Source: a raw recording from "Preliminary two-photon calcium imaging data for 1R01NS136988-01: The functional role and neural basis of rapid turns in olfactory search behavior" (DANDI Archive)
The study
In the fruit fly's central complex, GLNO neurons relay self-motion information through the paired noduli to the compass (EPG) neurons, which track heading. The collection was made to ask how mechanosensation contributes to estimating self-rotation during rapid flight turns (saccades). Left and right GLNO neurons were imaged in tethered flying flies during mechanical or visual stimulation simulating rotation at different speeds.

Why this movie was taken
It is one session of many, with mechanosensory stimulation; it was not chosen for its content and may be uneventful. Fly sub-05 is a 3-day-old female Drosophila (UAS-GCaMP7f; UAS-tdTomato x R76E11-Gal4). The two noduli lie one above the other; which is the fly's left is not stated. Left panel: GCaMP7f, brighter with calcium. Right panel: tdTomato, an activity-independent reference, same field. Channels were assigned from their dynamics because the file labels appear swapped. The clip runs 0 to 59.67 s in 157 frames, about 0.38 s apart, each averaging 6 raw frames (15.7 per s), so faster changes are blurred. Background was subtracted, smoothing applied and contrast fixed separately per panel; motion and bleaching were not corrected. Stimulus times, wing movements and scale are not given.

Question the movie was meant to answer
Does GLNO calcium in each nodulus change during a flight session with mechanosensory stimulation, and how do the two sides compare, judged against tdTomato?

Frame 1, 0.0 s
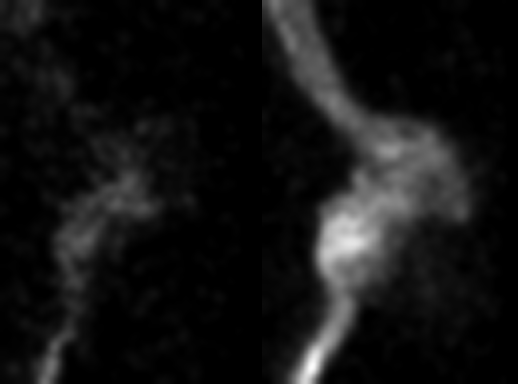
The two noduli hold the axon terminals of GLNO neurons, which gather self-motion signals in the gall and lateral accessory lobe. Connectome work shows that GLNO axons contact PEN neurons, the cells that shift the EPG heading bump around the compass as the fly turns. Because each side feeds one nodulus, rotation can be encoded as a difference between left and right, probably with the two sides driven in opposite directions during a turn. This session asks whether mechanical stimulation simulating rotation, felt by an unidentified sensor such as the antennae or halteres, changes terminal calcium, and whether both sides follow.

tdTomato outlines the anatomy: an axon bundle enters each nodulus and spreads into a terminal field, with the lower field and its bundle brighter. That asymmetry reflects label, neurite density or focus, not activity.

GLNO calcium is low in both terminals now. GCaMP7f only faintly traces the lower nodulus, its bundle and the adjoining part of the upper nodulus, while the upper bundle is barely detectable despite clear tdTomato. The neurons are therefore probably near baseline, with no convincing difference in activity between sides. The frame does not show whether the fly is flying or being stimulated.

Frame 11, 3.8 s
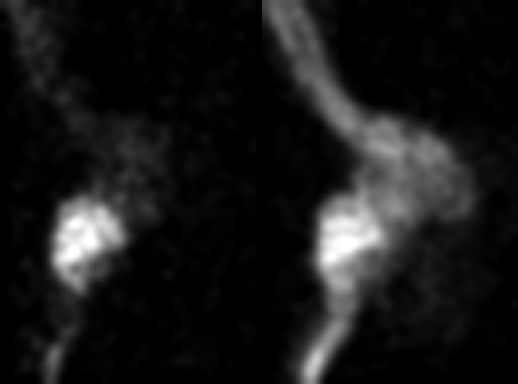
The two GLNO populations have swapped activity: the upper nodulus was moderately active first, then the lower one surged as the upper fell. Calcium in the upper terminals rose unevenly, strongest near 1.1 s and again around 2.7 to 3.1 s, while the lower terminals stayed weak. Between 3.1 and 3.8 s, GCaMP7f jumped throughout most of the lower field and faded in the upper to a faint haze.

tdTomato shows both terminal fields still in place, so movement or lost focus cannot explain the opposite changes. The lower tdTomato field also brightened slightly in the same pattern, possibly from GCaMP bleed-through or a small focal shift. The lower bundle stayed dim, so the rise is concentrated in the terminals, probably through presynaptic voltage-gated calcium channels opened by a burst of spikes.

This supports the push-pull idea: PEN neurons would receive a side difference that reverses sign. Whether a stimulus or the fly's own turn drove it cannot be told.

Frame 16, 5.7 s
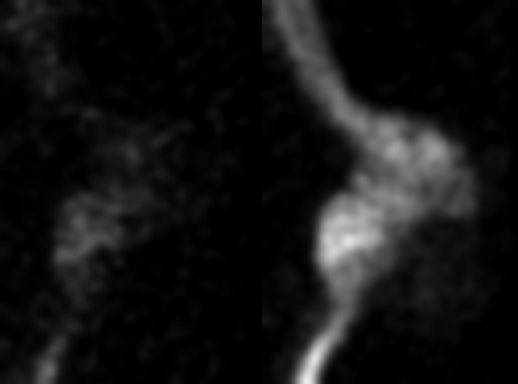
The lower GLNO terminals are recovering from their burst, and both sides are back near the low state seen at the start. GCaMP7f in the lower nodulus falls at every step from 3.8 s, is clearly dimmer by 4.6 s and is only a faint trace by 5.7 s. A rise completed within about 0.7 s is thus followed by a decline of nearly 2 s. Calcium pumps and exchangers clear the terminals while the indicator releases calcium, but the slow slope probably also means that firing tapered off rather than stopped at once.

The upper terminals stay weak throughout, with no clear rebound as the lower side quiets. The two sides are therefore not a strict seesaw: both can be low together, which probably leaves PEN neurons with little left-right difference. The lower tdTomato field dims slightly alongside GCaMP7f, which fits the suspected bleed-through, but it keeps its shape and most of its brightness, so the fall is mainly calcium.

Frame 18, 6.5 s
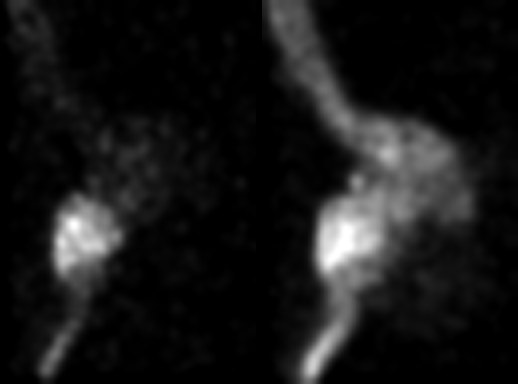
The lower GLNO terminals are firing a second burst, less than 3 s after the first. GCaMP7f in the lower nodulus edges up at 6.1 s, then roughly doubles by 6.5 s to about three times its level at 5.7 s and fills most of the field. The axon bundle is still dim, so at onset calcium rises mainly in the terminals. Repetition on one side suggests a recurring drive, either a repeated stimulus or successive turns by the fly.

This burst begins with both sides low and without upper activity just before it. The upper terminals remain a faint haze; any inhibition of them would be hard to see so near the floor. PEN neurons would again receive a strong one-sided signal.

tdTomato changes slightly: a small spot appears between the noduli and the lower field brightens by about 14%, while the upper field keeps its brightness. The spot suggests the brain moved a little, perhaps as the fly moved, but this cannot account for the much larger GCaMP7f rise.

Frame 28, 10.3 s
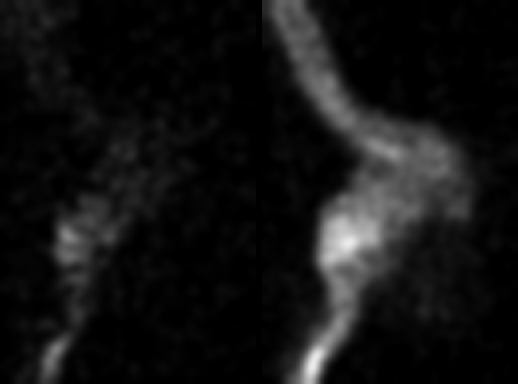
The lower GLNO neurons sustained their second burst before winding down, giving a longer response than the first. GCaMP7f in the lower terminals keeps climbing past 6.5 s, stays near its peak from 7.3 to 8.0 s, then falls to a patchy remnant by 10.3 s. That decline of more than 2 s is probably too slow for calcium clearance and indicator unbinding alone (GCaMP7f signals halved in about 0.3 s in fly visual neurons, PMC10060165), so firing probably tapered off under a prolonged or weakening drive.

The incoming axons took part too, slightly later: GCaMP7f in the lower bundle is highest at 7.6 to 8.4 s, as the terminals begin to fall, and much weaker at 10.3 s, although tdTomato there is about the same.

The upper terminals stay near the floor and do not rebound. Their haze is faintest at 8.4 to 9.2 s, after the peak, and never clearly below its level in quiet moments, so inhibition from the lower side is not shown. The brain shifts sideways briefly at 9.6 to 9.9 s, after the decline had begun, so movement does not explain it.

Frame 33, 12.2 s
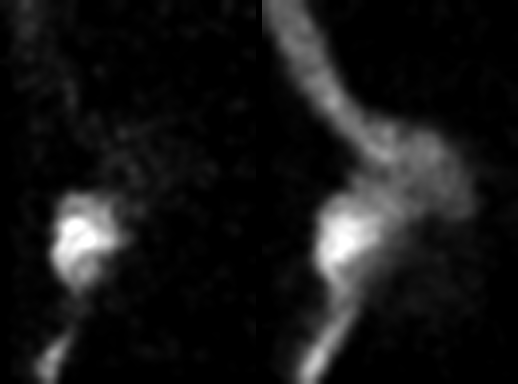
The lower GLNO terminals are firing a third burst, again after settling near baseline. GCaMP7f in the lower nodulus fades further by 10.7 s, edges up at 11.1 s and jumps by 11.5 s, then dips slightly before climbing to its brightest of this interval at 12.2 s. This stepped rise probably reflects fluctuating or repeated drive. Roughly 3 s separated the first two onsets but about 5 s the last two, which fits irregular turns by the fly or unevenly spaced stimuli better than a simple fixed rhythm.

The faint haze in the adjoining upper terminals is no lower during the burst than it was at 10.7 s, when the lower side was quiet, so this burst gives no evidence of opposing inhibition; any such effect would be hidden near the floor. The axons below the lower nodulus brighten modestly with the burst, by about a third, while the terminals gain almost fourfold. Spikes therefore probably travel down the bundle, with the larger calcium rise at the terminals. PEN neurons would probably receive another one-sided signal.

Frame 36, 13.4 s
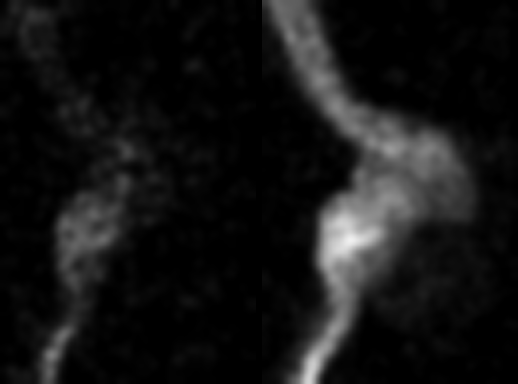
The lower GLNO terminals come down from their third burst more quickly than from the second. GCaMP7f in the lower nodulus falls at every step after 12.2 s: to about three-quarters of its peak by 12.6 s, about half by 13.0 s, and a dim, patchy signal by 13.4 s. A loss of most of the signal in about 1.2 s is closer to what calcium extrusion and indicator unbinding could produce alone, so firing probably dropped sharply here rather than tapering. The drive thus seems to vary in duration from burst to burst.

tdTomato keeps the lower field bright, so the fall is mainly calcium. The axons just below the nodulus become slightly clearer in GCaMP7f at 12.6 to 13.0 s as the terminals dim, without a matching gain in tdTomato. Axonal calcium therefore probably lags that in the terminals and clears more slowly.

The upper terminals regain only a thin haze beside the lower nodulus. This return is compatible with release from weak inhibition, but the absence of a clear rebound leaves opposing inhibition unproven. PEN neurons would probably see the side difference shrink.

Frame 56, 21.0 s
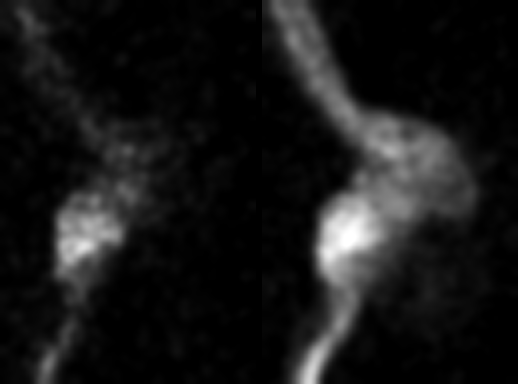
The two GLNO populations are now trading activity: upper to lower, back to upper, then to lower again. GCaMP7f rises in the upper terminals from 14.2 s, about a second after the lower burst ended, and is strong at 14.5 s while the lower ones are weak. Then the lower side takes over, rising at 16.1 s to a peak near 17.2 s and staying high at 18.4 s as the upper falls to its floor. By 19.5 to 19.9 s the upper terminals are active again and the lower nearly dark, and by 21.0 s the lower side has fired once more over a fading upper haze.

tdTomato holds both fields in place, so these reversals are neural. They strengthen the push-pull idea: the sides probably receive opposite rotation signals, perhaps sharpened by mutual inhibition, though rebound and a reversed drive look alike here. PEN neurons themselves flip-flop between the noduli as a walking fly turns one way and the other (PMC5440168). In this fly they would see the side difference flip sign repeatedly, as alternating turns or stimuli would produce.

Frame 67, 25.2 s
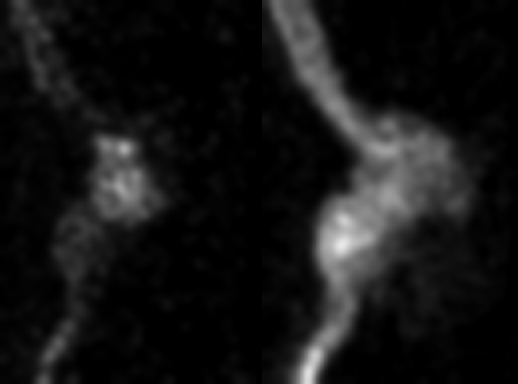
The GLNO populations complete another lower-to-upper handover, after the lower side fires one more burst. Calcium in the lower terminals decays from 21.0 s, and by 22.6 s both sides are weak and nearly balanced. The lower side then surges within about 0.4 s, stays strong at 23.7 s and is dim by 24.5 s, while the upper haze sinks almost to the floor.

Upper terminals then rise by 25.2 s, with the lower ones faint. Because the upper side was still quiet at 24.5 s, after most of the lower decline, a fresh opposite drive or delayed rebound fits better than two signals changing in exact mirror image. Not every lower burst is followed by upper activity: the decay at 22.6 s brought only a haze.

Upper calcium fills the part of the tdTomato field nearer the lower nodulus, leaving the outer part dark; that part may hold less active neurites or other driver-labelled cells. Lower tdTomato dims too, but much less than GCaMP7f, so the reversal is mainly neural, and PEN neurons would probably see the side difference change sign.

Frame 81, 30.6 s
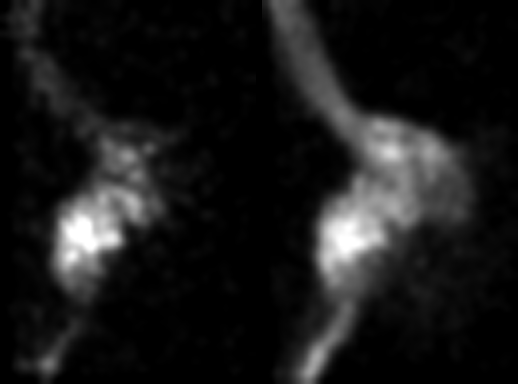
The upper GLNO terminals hold the activity for several seconds while the lower side rests, then the lower side abruptly fires again. Upper calcium is still strong at 26.0 s, sinks to about half its rise by 27.9 to 28.3 s, recovers fully at 28.7 to 29.1 s and fades again by 29.8 s. This second rise comes with no lower burst visible beforehand, so it fits renewed drive to the upper neurons better than rebound from inhibition.

The lower terminals climb from a faint trace at 29.8 s to an intermediate level at 30.2 s and their bright state at 30.6 s. Upper calcium first drops as the lower side rises, then nearly doubles again at 30.6 s, with a curved strand beside the lower nodulus brighter. Lingering calcium cannot explain a fresh rise, so brief co-activation is likelier, which argues against strict, instantaneous mutual inhibition. The brain also moves at this moment, for tdTomato in both axon bundles dims by about 15%. A changed focal plane could exaggerate the overlap, although upper tdTomato gains only about 10% and a similar movement at 9.6 s brought no upper signal. PEN neurons would probably now receive a lower-dominated signal.

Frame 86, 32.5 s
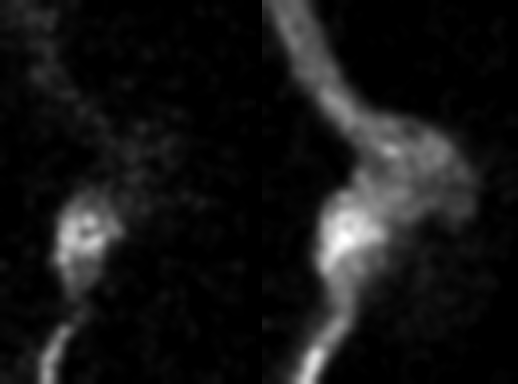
The overlap resolves into lower-side dominance: the upper GLNO neurons fall quiet while the lower ones keep firing for more than a second, then begin to wind down. Upper calcium is still clear at 31.0 s, mostly gone by 31.4 s and almost at the floor by 32.1 s. This loss within about a second fits residual calcium being cleared after firing stopped, so the co-activity at 30.6 s was probably a brief transition rather than a lasting shared state. Inhibition from the lower side or loss of upper drive could equally have ended it.

GCaMP7f in the lower terminals stays high, dips at 31.7 s, recovers by 32.1 s and drops markedly by 32.5 s. The dip probably reflects uneven drive. tdTomato keeps the lower field bright, so the final drop is mainly calcium. The lower axon bundle becomes clearer in GCaMP7f, about twice as bright at 32.1 s as at 31.0 s. Part of this is the brain settling back into place, because tdTomato recovers too, but by less than half, so the axons probably joined the burst with a delay. PEN neurons probably receive a shrinking, but still lower-dominated, signal.

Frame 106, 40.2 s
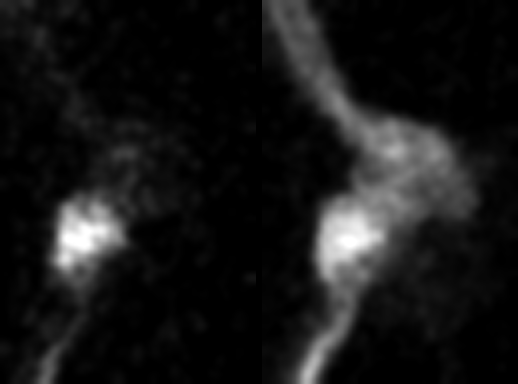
The lower GLNO neurons fire three more times, while the upper side gets only one weak turn. GCaMP7f in the lower terminals drops to under half its burst level by 32.9 s and then climbs again to a moderate peak at 33.7 s, so drive returned within about a second. By 35.2 s the lower side has dropped and the upper terminals next to it are modestly active, a handover that reverses by 36.3 s.

The next lower decline is different: from 37.5 to 39.0 s both sides sit near the floor, with only haze in the upper nodulus throughout. A lower burst ending is therefore not enough to produce upper activity, which favours separate opposite drive over automatic rebound. The upper haze in this lull is as faint as during lower bursts, so those bursts need not be actively suppressing it.

The lower terminals then surge from 39.8 s to a very bright state by 40.2 s. Lower tdTomato brightens only modestly, so the surge is mainly calcium. PEN neurons would probably receive a strong one-sided signal, starting from near balance.

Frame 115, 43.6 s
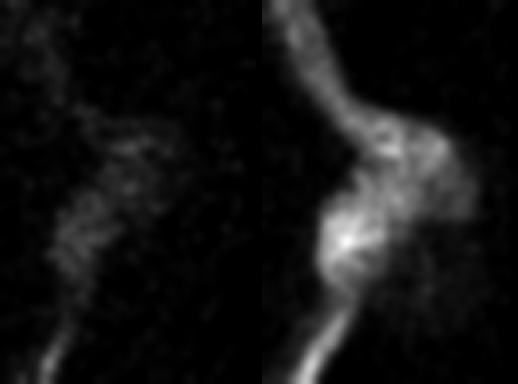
The lower GLNO neurons hold a strong burst for about 2 s, then shut down, leaving both sides low and nearly balanced. GCaMP7f in the lower terminals stays high from 40.2 to 42.1 s, so spiking probably continued under sustained drive rather than ending as a brief pulse. It then falls clearly by 42.5 s, further by 42.8 s, and to a faint trace by 43.6 s. Losing most of the signal in about 1.5 s fits a sharp drop in firing followed by calcium clearance and indicator unbinding.

The incoming axons brighten after 40.2 s and remain visible at 42.8 s as the terminals fade, with little matching change in tdTomato. They probably joined the burst and cleared calcium more slowly, though small focal shifts could contribute.

The upper terminals regain only a thin haze, again without a clear handover. Lower tdTomato dims only modestly, so the fall is mainly calcium. PEN neurons probably lose most of their one-sided input.

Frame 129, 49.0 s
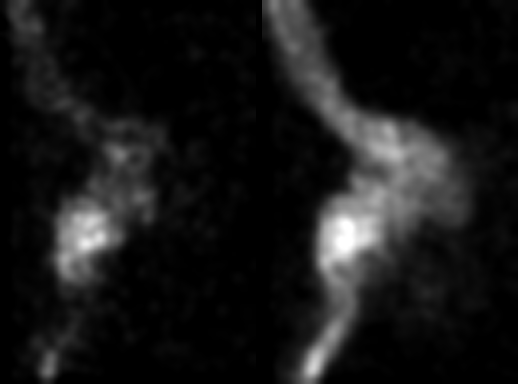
The two GLNO populations resume rapid alternation: upper, lower, upper, lower within about 5 s. Upper calcium jumps from haze at 43.6 s to strong by 44.4 s, about a second after the lower side finished its decline. It then fades patchily until both sides are low and nearly balanced at 46.3 s. The lower terminals rise to about half their usual burst size by 47.0 s with the upper at its floor. The exchange is under way at 47.4 s, when both are moderately bright, and complete by 47.8 to 48.2 s. By 49.0 s the lower side is bright again over patchy upper calcium that is probably still clearing.

The pause at 46.3 s shows that one side can quiet well before the other fires, which fits successive opposite drives better than a tightly coupled mutual-inhibition switch. The upper axons are clearer in GCaMP7f at 45.5 and 48.2 s without matching tdTomato gains, suggesting they weakly share the activity.

tdTomato keeps both fields in place, with only modest lower brightening at 49.0 s, so the reversals are neural. PEN neurons would probably see the side difference flip sign within about a second, as rapid opposite turns or stimuli would produce.

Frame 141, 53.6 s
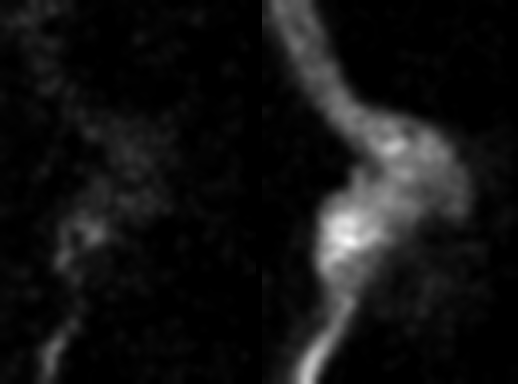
The two GLNO populations overlap, trade dominance twice more, then both fall quiet. Upper calcium drops further at 49.3 s while the lower terminals climb, then more than doubles by 49.7 s with the lower side still near its peak, and both stay high at 50.1 s. This is a fresh upper rise, so both sides can gain calcium together, which argues against strict mutual exclusion, although a switch faster than calcium clearance could look similar. The brain moves during the overlap, as it did at 30.6 s, and tdTomato brightens by 15 to 20% in the upper field while dimming in both axon bundles. A focal change may therefore exaggerate the joint activity, but it is too small to explain all of it.

The upper side leads at 50.5 s as lower calcium drops, then the lower side surges by 50.9 to 51.3 s while the upper fades. Lower calcium falls to a weak trace by 52.8 s and nears baseline by 53.6 s, with no upper handover yet. The lower axons outlast the terminals in GCaMP7f, perhaps from slower clearance, though tdTomato is strong there too. PEN neurons probably now receive little side difference, as when turning drive pauses.

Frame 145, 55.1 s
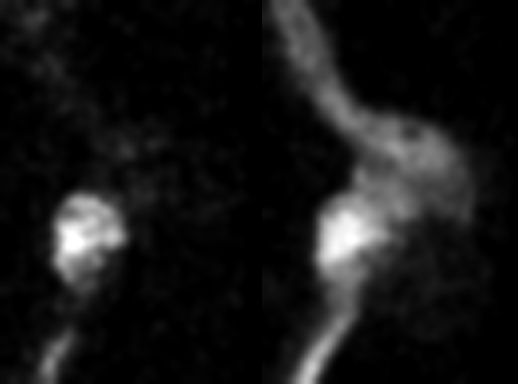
The lower GLNO neurons fire again after only a brief lull, and this time they build up in stages. GCaMP7f in the lower terminals begins to rise by 53.9 s, roughly levels off between 54.3 and 54.7 s, then jumps to a very bright state by 55.1 s. Several earlier bursts gained most of their signal within about 0.4 s, so drive probably started weakly here and then strengthened, as with a slowly developing turn or two stimuli in succession.

No upper handover separates this burst from the last, so alternation between sides is not obligatory. The upper haze is slightly clearer at 53.9 s, then thins to near its floor as the lower side grows, again compatible with weak opposing inhibition or loss of drive.

The lower axons brighten too, by about half at 55.1 s, while the terminals gain fourfold; tdTomato in the bundle hardly changes. They probably carry the same spikes with a smaller calcium rise. Lower tdTomato brightens only modestly, so the terminal rise is mainly calcium, and PEN neurons would probably again receive lower-dominated input.

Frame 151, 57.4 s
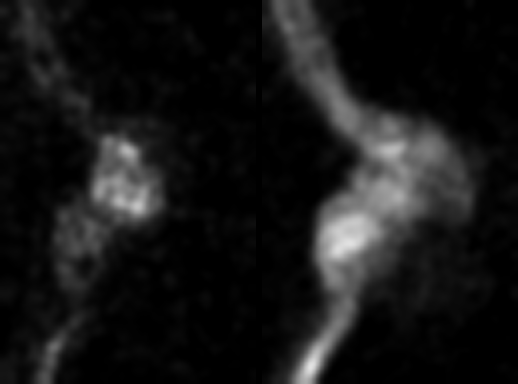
The GLNO populations make a fast handover: the lower side holds its burst for about 1.5 s, then shuts down as the upper side fires. GCaMP7f in the lower terminals stays high through 56.6 s, with only modest dimming, so spiking probably continued. It drops sharply by 57.0 s, when only a slight haze appears in the upper terminals, and these surge by 57.4 s as the lower signal sinks to a faint residue.

This handover takes under a second, unlike the lull at 46.3 s, so lower offset and upper onset are not locked to a fixed delay. Drive that reversed quickly, like a rapid opposite turn or stimulus, would explain it; release from inhibition could contribute.

The upper axons also become clearer in GCaMP7f without matching tdTomato, so they probably share the activity. tdTomato in the active upper terminals rises by about 40% from 56.6 s, as bleed-through with some refocusing would produce, against a more than sixfold GCaMP7f rise, so the handover is mainly neural. PEN neurons probably see the side difference flip sign.

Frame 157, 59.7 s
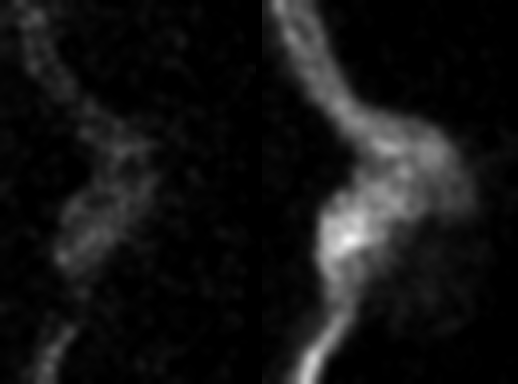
The upper GLNO neurons end their burst and the lower ones make only a feeble response, so the session closes with both sides near the level at which it began. Upper terminal calcium stays high through 58.1 s, drops by about a third at 58.5 s and is low by 59.7 s, consistent with firing that stopped soon after 58.1 s and calcium then clearing. The lower terminals strengthen slightly from 58.5 s to a small, patchy maximum at 59.3 s, well under half the brightness of most earlier bursts, then fade. Lower tdTomato stays nearly constant, so this is probably weak drive, though a small focal shift cannot be excluded. The end of an upper burst, like that of a lower one, therefore need not trigger a full opposite response.

Over the minute, GLNO calcium changed strongly on both sides, mostly in alternation, with more frequent bursts on the lower side. Overlaps and shared lulls favour separate, usually opposing drives over a strict switch. Without stimulus or wing records, mechanosensory input cannot be separated from the fly's own turns.

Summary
GLNO neurons gather self-motion signals and end in the paired noduli, where connectome work shows them contacting the PEN neurons that shift the compass heading bump (PMC9477501). Calcium began low on both sides (0.0 s). Upper terminals rose moderately at about 1 to 3 s, then lower ones burst by 3.8, 6.5 and 11.5 to 12.2 s with little upper activity. From 14.2 s the sides often traded activity, each usually falling as the other rose, including quick reversals at 47.0 to 49.0 s and 56.6 to 57.4 s. They overlapped at 30.6 to 31.0 and 49.7 to 50.1 s and were quiet together at 37.5 to 39.0, 46.3 and 53.6 s. Onsets often took about 0.4 s, whereas declines lasted about 1 to 3 s, as calcium clearance plus variable firing would produce. The last upper burst ended after 58.1 s, leaving both sides low at 59.7 s. PEN neurons probably received a left-right difference that repeatedly changed sign.

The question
The movie answers this partly. GLNO calcium clearly changed in both noduli, by five- to sixfold from floor to peak on each side, so similar relative sizes underlie the brighter lower signal. The lower side was active more often, in about 40% of frames against 30% for the upper (15 bursts against 11). The sides mostly alternated, as at 14.2 to 21.0, 47.0 to 49.0 and 57.0 to 57.4 s, but not strictly: both were low in about a quarter of frames and both active in about 4%. tdTomato kept both fields in place and changed by 40% or less, mostly in step with GCaMP7f as bleed-through would, so the large changes are neural; small ones, such as the lower response at 59.3 s, are uncertain. Three other flies, two in mechanosensory sessions and one in a visual session, alternated more strictly (correlation between sides -0.66 to -0.80, against about -0.45 here). Alternation is therefore not special to mechanosensory stimulation. Without stimulus times, wing records or left-right identity, the movie cannot show whether mechanical stimulation caused it.

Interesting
1. Handovers are loosely coupled, with variable delays, shared lulls and occasional co-activity, and the quiet side is no dimmer during the other's burst than in a shared lull (37.5 to 39.0 s). This could mean separate, usually opposing inputs rather than a tight mutual-inhibition switch. I am confident of the lulls but less so of the overlaps: the brain moved during both long ones (30.6 and 49.7 s), though a similar movement at 9.6 s brought no upper signal. Averaging and slow clearance also blur switches. Faster volumetric imaging while silencing one side, with wing records, would test it.

2. Upper calcium fills the part of the field nearer the lower nodulus, while the outer tdTomato-labelled part stays dark and flat all session (30.6, 49.0 s). Published work places the GLNO cell labelled by R76E11 in the dorsal nodulus only (PMC6283239), so the driver may label other cells there, or some neurites may be inactive. I am confident of the pattern, though unequal GCaMP7f expression could explain it. Sparse labelling or a GLNO-specific split-GAL4 line would test it.

3. Axon calcium follows terminal calcium on both sides, about 0.4 s later. In the lower bundle the change is also smaller, about fourfold against sixfold in the terminals, so the bundle can look dim at burst onset (30.6, 49.0 s) and bright as the terminals fade (8.4, 42.5 s). Calcium entry may be strongest at release sites, with slower build-up and clearance in the axons. Another possibility is local control: PEN and other columnar neurons connect back onto these terminals (PMC9477501). My confidence in the lag is moderate, because it equals one averaged frame and focus matters. Full-rate calcium and voltage imaging, with presynaptic calcium-channel knockdown, would test it.

